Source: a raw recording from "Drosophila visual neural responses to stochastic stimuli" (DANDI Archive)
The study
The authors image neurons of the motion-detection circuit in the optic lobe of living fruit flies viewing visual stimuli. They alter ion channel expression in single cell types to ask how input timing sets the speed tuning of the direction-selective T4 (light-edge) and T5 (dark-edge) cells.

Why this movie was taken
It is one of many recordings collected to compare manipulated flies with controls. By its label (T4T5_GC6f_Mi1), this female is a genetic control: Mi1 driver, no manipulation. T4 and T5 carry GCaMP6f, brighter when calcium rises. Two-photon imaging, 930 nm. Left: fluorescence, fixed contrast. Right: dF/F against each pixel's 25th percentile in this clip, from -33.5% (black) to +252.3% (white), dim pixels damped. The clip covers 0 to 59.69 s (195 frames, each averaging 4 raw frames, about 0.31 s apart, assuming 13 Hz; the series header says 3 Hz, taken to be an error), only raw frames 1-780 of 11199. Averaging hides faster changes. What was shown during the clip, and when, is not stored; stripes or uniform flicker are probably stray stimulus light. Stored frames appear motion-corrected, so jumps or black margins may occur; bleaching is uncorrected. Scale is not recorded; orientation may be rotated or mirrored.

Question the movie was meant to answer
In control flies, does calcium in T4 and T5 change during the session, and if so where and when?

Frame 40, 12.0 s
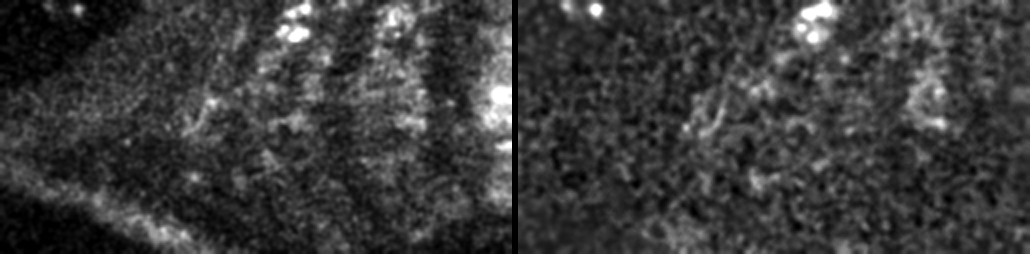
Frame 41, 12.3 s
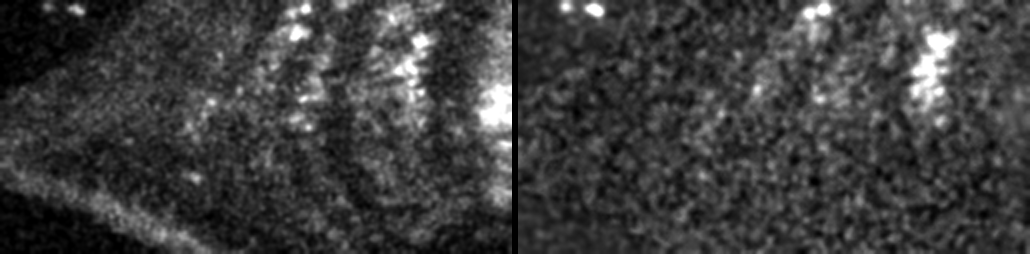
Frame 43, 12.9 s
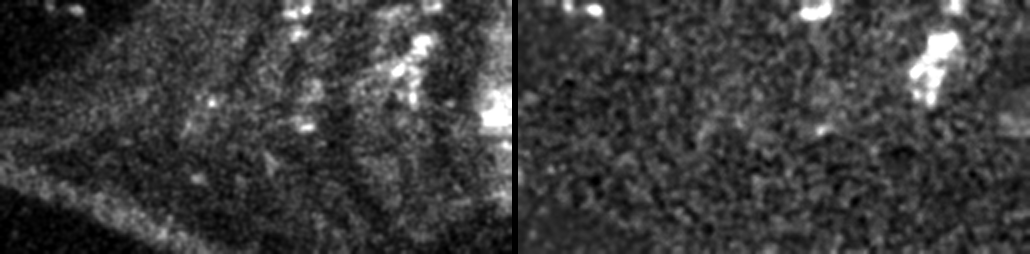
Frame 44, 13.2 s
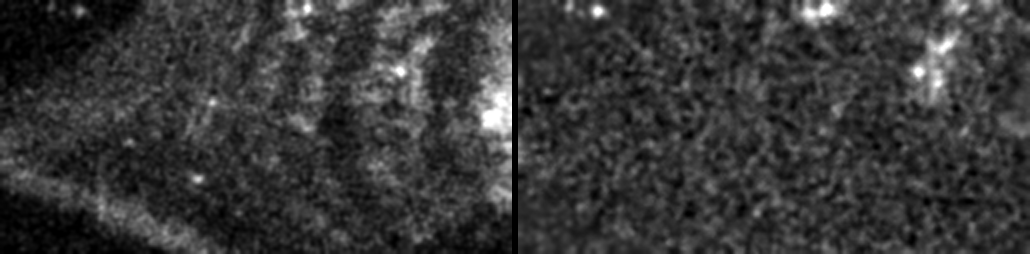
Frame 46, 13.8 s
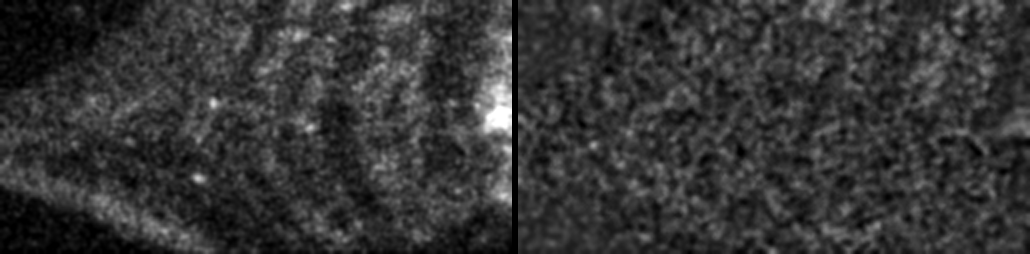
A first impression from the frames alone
The second band may contain two parallel sublayers, used in matching light and dark pairs. Seen: at 12.3-12.9 s (light rising) the chain of swellings lies on the flank facing the very bright region, and the 25.2 s rise (light falling) favours that same flank. At 33.5 s (rising) and 45.8 s (falling) the strongest signal at about the same level lies in the middle and opposite part of the band, although the 33.8-34.2 s response then spreads toward the outer flank. Established: T4 and T5 cells with the same preferred direction share a lobula plate layer, and neighbouring layers can prefer opposite directions. Inference: what the notes treat as one band may be two layers, with the first light and dark changes driving one and the next pair driving the other. The notes discuss differences between bands but not this split within a band.

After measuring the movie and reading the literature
Two neighbouring motion layers respond to different sweeps
One apparent band of motion-detecting nerve endings in the fly's visual system behaves like two thin neighbouring layers, with successive brightenings and successive dimmings favouring different layers, as known anatomy predicts, but neat light/dark matching is not shown in this fly.

Tests the claim needs and cannot have: stimulus direction, many repeats of each event, and a layer marker. A test that could be run went against it: light and dark responses of the same cycle do not match in this movie (0.06 against 0.39 for same polarity; matched rows 0.09 and 0.15 against 0.43 and 0.50). Map reliability of 0.66-0.90 means noise does not explain this.

What is seen is a split in depth. T4 and T5 axons end in four thin lobula plate layers, each serving one direction; T4 reports light edges and T5 dark ones. Mean fluorescence across the straightened band has two humps, and events peak near them. The second light response lies inward of the first in 11 of 11 scorable rows, and the second dark response inward of the first in 10 of 10, by about 9-10 pixels. Displacement is at most 0.45 pixel. These rows come from two light and two dark events, so they show a spatial difference, not a repeated rule.

Exceptions: the first dark event is mixed in the upper band and lies closer to the second light event than to the first. The second dimming later drives the outer sublayer at frames 161-168. The second light event spreads outward within a second. The first band shows no clean split.

In other flies, cycle-matched light/dark stripes are clear in 2 of 5 (rec_15983331 and rec_15983194), undecided in 2 and contradicted in 1. With this movie, that is 2 of 6 for, 2 against and 2 undecided. In the two clear flies the stripes lie in the other band and in reversed order. A different imaging plane, mounting or stimulus axis could explain that; none was tested.

The best account is ordinary: two adjacent T4/T5 layers with different preferred directions, driven differently by successive edges. Opposite direction remains inference. PMC5582866 is nearest: subtypes project to layers by preferred direction; a review adds that adjacent layers are opposite and that T4 and T5 split light and dark edges. Nothing of principle is left as new.

Four-frame averaging cannot create a sideways shift this large, but the one-minute excerpt has too few cycles to exclude chance in the pairing. The source paper could not be opened, so whether it plots this is unknown.

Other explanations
1. Residual image motion. Against: at most 0.45 px vs 9-10 px row-centroid shifts. About 1%.
2. Chance recruitment of a few terminals in one layer. For: four main events, sparse swellings, mixed first dark event. Against: two-humped mean image, stripes in two other flies. About 8%.
3. Oblique retinotopic stripe, depth confused with position. For: oblique line at frame 110, light and dark events at different levels. Against: shifts hold at matched rows, 11/11 and 10/10. As sole cause about 3%; as contributor about 40%.
4. Stray light or display. Against: slow broad glow, frame-wide median removed, almost no saturation. About 1%.
5. Sorting by polarity and position rather than cycle. For: the main movie's 0.39 vs 0.06, and rec_15982851 (0.62 vs 0.32). Against: two other flies sort by cycle. It can coexist with layers.
6. The late outer dark response is a separate stimulus or a delayed edge. Undecidable without the stimulus log.

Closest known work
Nearest: PMC5582866 (passages opened): T4/T5 project by preferred direction into four lobula plate layers; Figure 4's caption describes an example pixel-wise tuning map with almost identical preferences within each layer. Same: layer-specific T4/T5 calcium. Differs: known stimuli. Left as new: nothing of principle; only this fly's unexplained mixed and late dark responses.
PMC7069908 (passages opened): review; T4 to light and T5 to dark edges, adjacent layers opposite. Same: predicts both the split and shared light/dark layers. Differs: controlled stimuli.
PMC5047565 (first 12,000 characters opened): terminal regions for cardinal and diagonal motion; diagonal motion overlaps two cardinal regions, a possible cause of mixed recruitment. Differs: gratings.
PMC5737883 (passages opened): layer 3 only; background.

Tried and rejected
- Motion, glow and saturation as causes: rejected.
- Matched-row, band-only pairing test in the main movie: came out against pairing.
- Odd/even-frame reliability 0.66-0.90, so noise does not explain that failure.
- Opposite travel along the band: no usable gradient.
- Same split in the main movie's first band: not found.
- Could not be run: alignment to stimulus direction (no log), repeats over the full recording (only 780 of 11,199 raw frames), depth markers.
- Projection, averaging, excerpting: single recorded images, no depth projection stated. Four-frame averaging blurs time and cannot shift position by 9-10 px, but hides order within 0.31 s. The excerpt has only about two cycles, so chance order cannot be averaged out.
- Event windows were chosen after seeing the main movie and reused elsewhere; they fit rec_15982851 poorly. Its light-event row shift also has opposite sign to its dark shift.

